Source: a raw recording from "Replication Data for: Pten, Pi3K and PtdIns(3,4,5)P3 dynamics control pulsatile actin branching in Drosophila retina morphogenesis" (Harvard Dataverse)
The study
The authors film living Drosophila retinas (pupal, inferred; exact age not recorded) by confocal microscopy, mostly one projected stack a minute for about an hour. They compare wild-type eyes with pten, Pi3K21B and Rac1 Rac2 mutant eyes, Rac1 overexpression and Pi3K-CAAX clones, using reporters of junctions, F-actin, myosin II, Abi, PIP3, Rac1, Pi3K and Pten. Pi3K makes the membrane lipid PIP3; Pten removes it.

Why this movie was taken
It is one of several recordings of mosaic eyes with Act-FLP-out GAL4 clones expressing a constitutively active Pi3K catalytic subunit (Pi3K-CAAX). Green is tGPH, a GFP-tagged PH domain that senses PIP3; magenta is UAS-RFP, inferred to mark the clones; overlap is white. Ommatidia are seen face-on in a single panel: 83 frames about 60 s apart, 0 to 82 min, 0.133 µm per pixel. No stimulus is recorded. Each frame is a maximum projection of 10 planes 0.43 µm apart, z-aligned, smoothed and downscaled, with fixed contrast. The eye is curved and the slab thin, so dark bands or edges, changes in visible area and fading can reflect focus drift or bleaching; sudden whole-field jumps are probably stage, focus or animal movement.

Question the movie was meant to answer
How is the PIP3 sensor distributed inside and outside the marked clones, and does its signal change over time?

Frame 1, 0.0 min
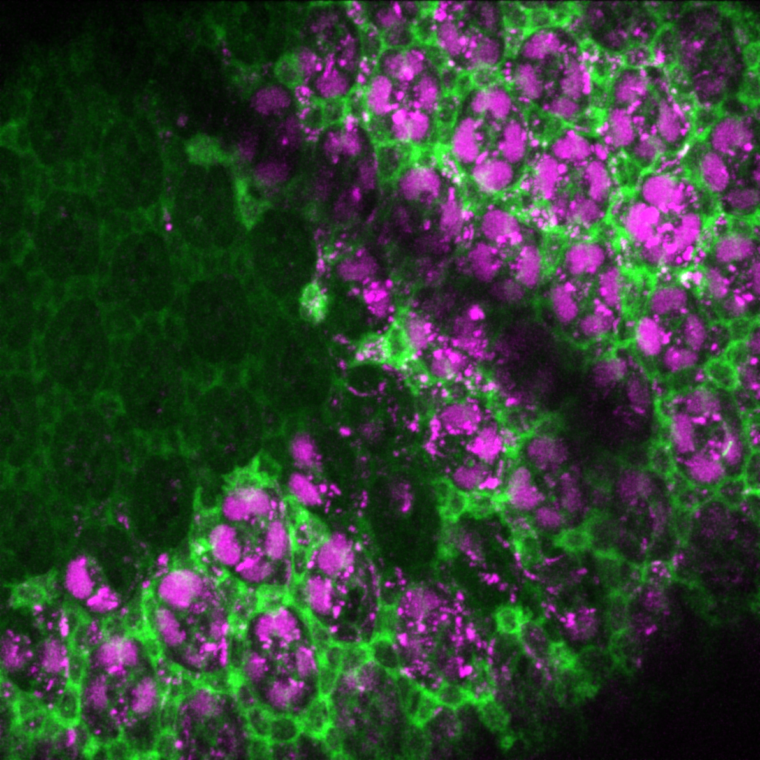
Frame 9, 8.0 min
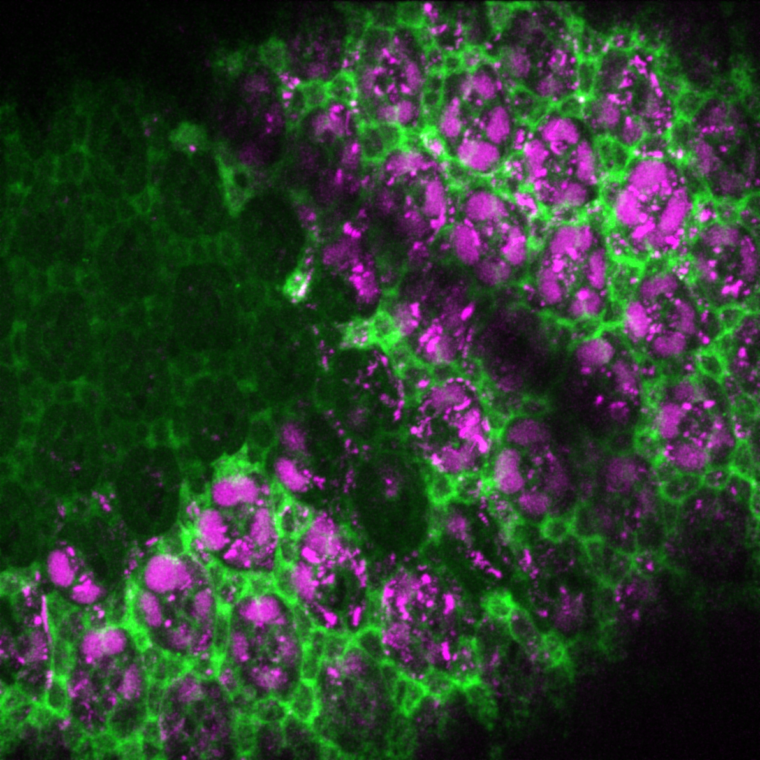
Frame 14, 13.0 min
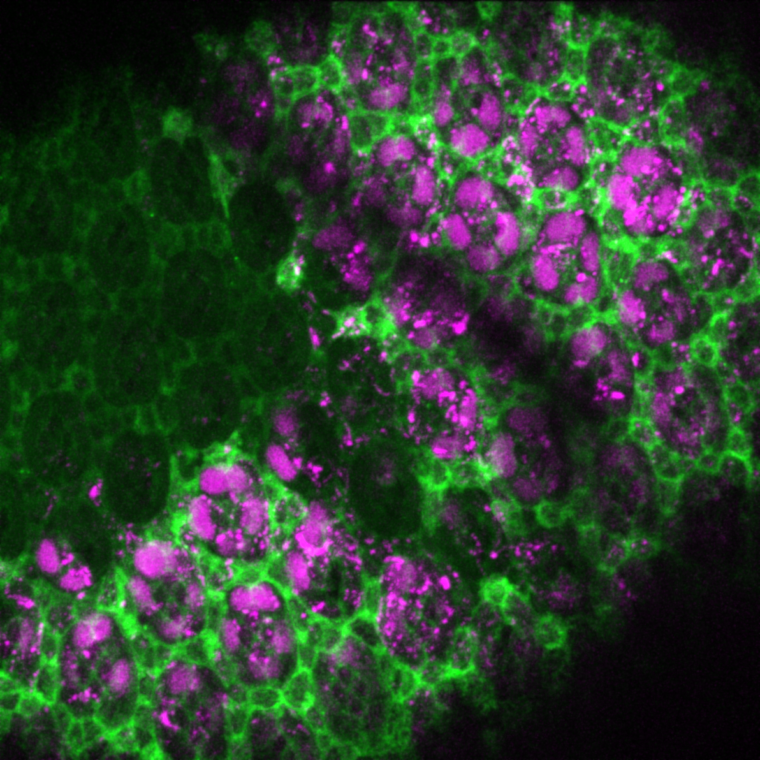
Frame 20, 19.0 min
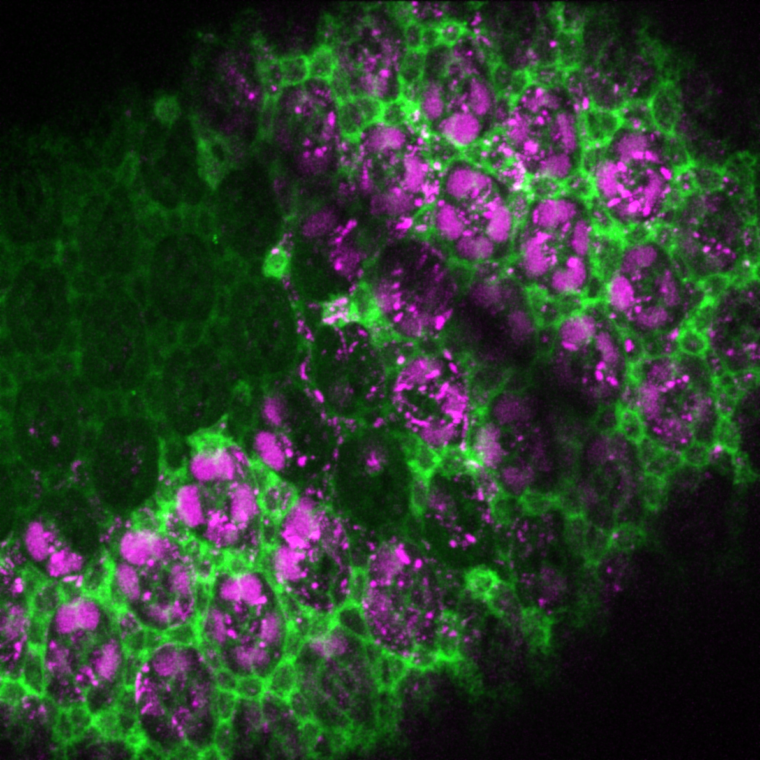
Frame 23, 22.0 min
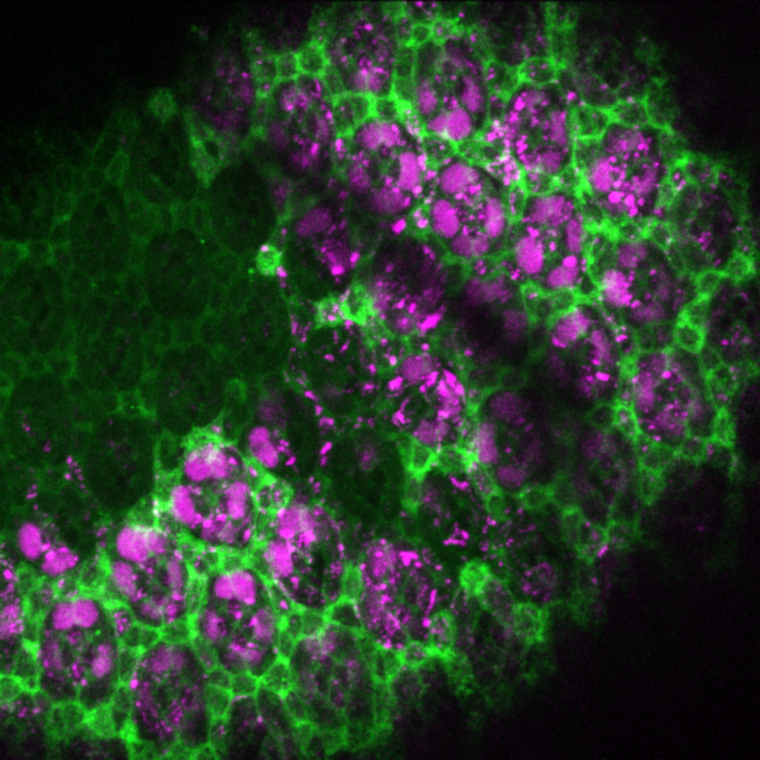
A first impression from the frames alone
RFP-bright ommatidial cells show almost no tGPH gain, while marked lattice cells beside them are strong. At the border, two intensely RFP-positive bodies sit in an ommatidium whose interior and rim stay nearly as tGPH-dim as unmarked tissue. Lattice cells a few micrometres away are bright. Because the ommatidium is only partly marked, low sensor inside full-clone ommatidia cannot be blamed only on lying deep in a clone. The same clone signal may raise PIP3 strongly in lattice cells but weakly in cone cells, through higher Pten, a small membrane area in this slab, low Pi3K-CAAX, or PIP3 held at another depth. The cone-cell identity is inferred.

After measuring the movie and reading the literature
Marked central eye cells do gain PIP3 sensor
Red-marked cell bodies in the middle of fly eye units look dim for the PIP3 sensor, but the small central profiles beside them are brighter than unmarked ones, so the claimed near-absence of response is mostly a matter of where one looks, while a weaker response than in lattice cells is left open.

Each unit of the fly eye has four cone cells inside two primary pigment cells, surrounded by lattice cells. The first reader saw RFP-bright bodies in border ommatidia with little PIP3 sensor (tGPH), next to bright marked lattice cells, and suggested that cone cells respond weakly to active Pi3K.

What could not be tested comes first. There is no cone-cell marker, neutral membrane marker, depth stack, RFP-only clone or kinase stain. Cell identity, depth and true membrane PIP3 are inferred.

The contrast is real in both ommatidia. Lattice beside them is 2.3 and 2.6 times brighter on the clone side than on the unmarked side, while the RFP bodies read about 53 units. Three of three other Pi3K-CAAX movies look alike.

"Almost no gain" does not hold. The bodies sit around a central rosette of small profiles, as expected if they are cone-cell bodies and the profiles are narrow apical ends. Profiles beside RFP bodies are brighter at their edges than those opposite: 1.30 times in A (12 of 12 windows), 1.33 in B (13 of 13), 1.58 in Q (13 of 13), and 1.47 in S, where only 9 of 13 windows agree. Rosette cores in 7 of 7 full-clone ommatidia exceed all 8 unmarked ones of their own movies. The one wild-type movie shows dark rosettes by eye.

Several measurements limit this. The inside of marked profiles brightens too, so edge contrast hardly changes in A (21.7 v 20.4). Core contrast divided by median overlaps in other3 and other4. An automatic rim test went against the reading in 2 of 5 ommatidia, though it missed profiles and mixed in pigment cells. A rise in sensor signal is therefore seen; that it is membrane PIP3 is not shown.

Maximum projection could produce part of the finding: lattice walls stack into bright ridges, and cell bodies and apical profiles from different depths share one plane. Six-frame averaging could blur edges, but the outlines also appear in single frames. Hand-placed regions add uncertainty. Bleed-through is unlikely, since green does not peak where RFP does.

A weaker gain in cone cells stays open. Edge ratios are below lattice ratios in both border ommatidia, but the unmarked edge includes pigment-cell cytoplasm. Core gain is near the lattice value in the main movie (2.2-2.8) and lower in the other two (about 1.4 and 1.75), where lattice was not measured. Higher Pten is untested.

The record does not address this, and the source paper could not be opened. The nearest opened paper, PMC5443664, shares the anatomy and mosaic logic but not PIP3. Verdict: mostly a misreading of where the membrane lies, with a low-probability graded difference left.

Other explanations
1. Cell-intrinsic brake in cone cells, such as higher Pten: fits the smaller edge ratio; not needed for dim bodies; untested, no Pten reading. About 20% as a real contributor.
2. Less Pi3K-CAAX in these cells: RFP reports GAL4 output, not the kinase; untested. About 10%.
3. Projection geometry (tall stacked lattice walls, small rosette) exaggerates lattice brightness: inferred; about 75% likely to contribute.
4. Primary pigment cytoplasm is part of the "unmarked edge" and lowers the measured cone ratio: likely; seen as a confound in checks.
5. Scattered or out-of-focus light from marked neighbours or deeper parts of the same cells causes the central rise: the rise in lumen gives this some support; against it, the bright outlines are central, beyond a dim ring, and follow the marked side. About 15% as the main cause.
6. RFP bleed-through causes the rise: under 5%; green does not peak where RFP is highest.
7. A clone-wide change in tGPH amount rather than PIP3: untested; about 15%.

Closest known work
Nearest opened: PMC5443664 (passages): four cone cells embedded in two primary pigment cells at 41 h, and mosaic ommatidia with some mutant cone cells. Same anatomy and mosaic logic; differs in being about cadherins and myosin, with no PIP3 result in the passages read.
PMC12848579 (opened, passages): primary cells form a collar around cone cells; cites the source for lattice-cell pulses; no PIP3 result in the passages read.
Malin et al. 2024 (source): not opened, no PMC id found.
PMC5470715 (abstract only): cone cells as retinal glia.
Left as new: at most a possible graded tGPH difference between cone and lattice cells in Pi3K-CAAX clones, which these data do not establish. None of ten searches returned a paper making that comparison.

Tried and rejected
Tracking in checks lost A and B at the frame 24 jump of 74 px; a check corrected it. A check (automatic lumen and outer rim) missed many profiles and mixed in primary pigment cytoplasm; pooled means were main 75.5 v 48.9, other3 81.6 v 72.7, other4 85.2 v 74.3, other2 87.7 v 53.0, but 2 of 5 within-ommatidium comparisons went against. Ommatidium S peak picking was unstable. Core circles in a check were hand-placed, and some unmarked ones off centre (other3 547,574; other4 511,514 and 665,446), which raises their values. My first version said core gain is similar to lattice gain; that holds only in main and is narrowed here.

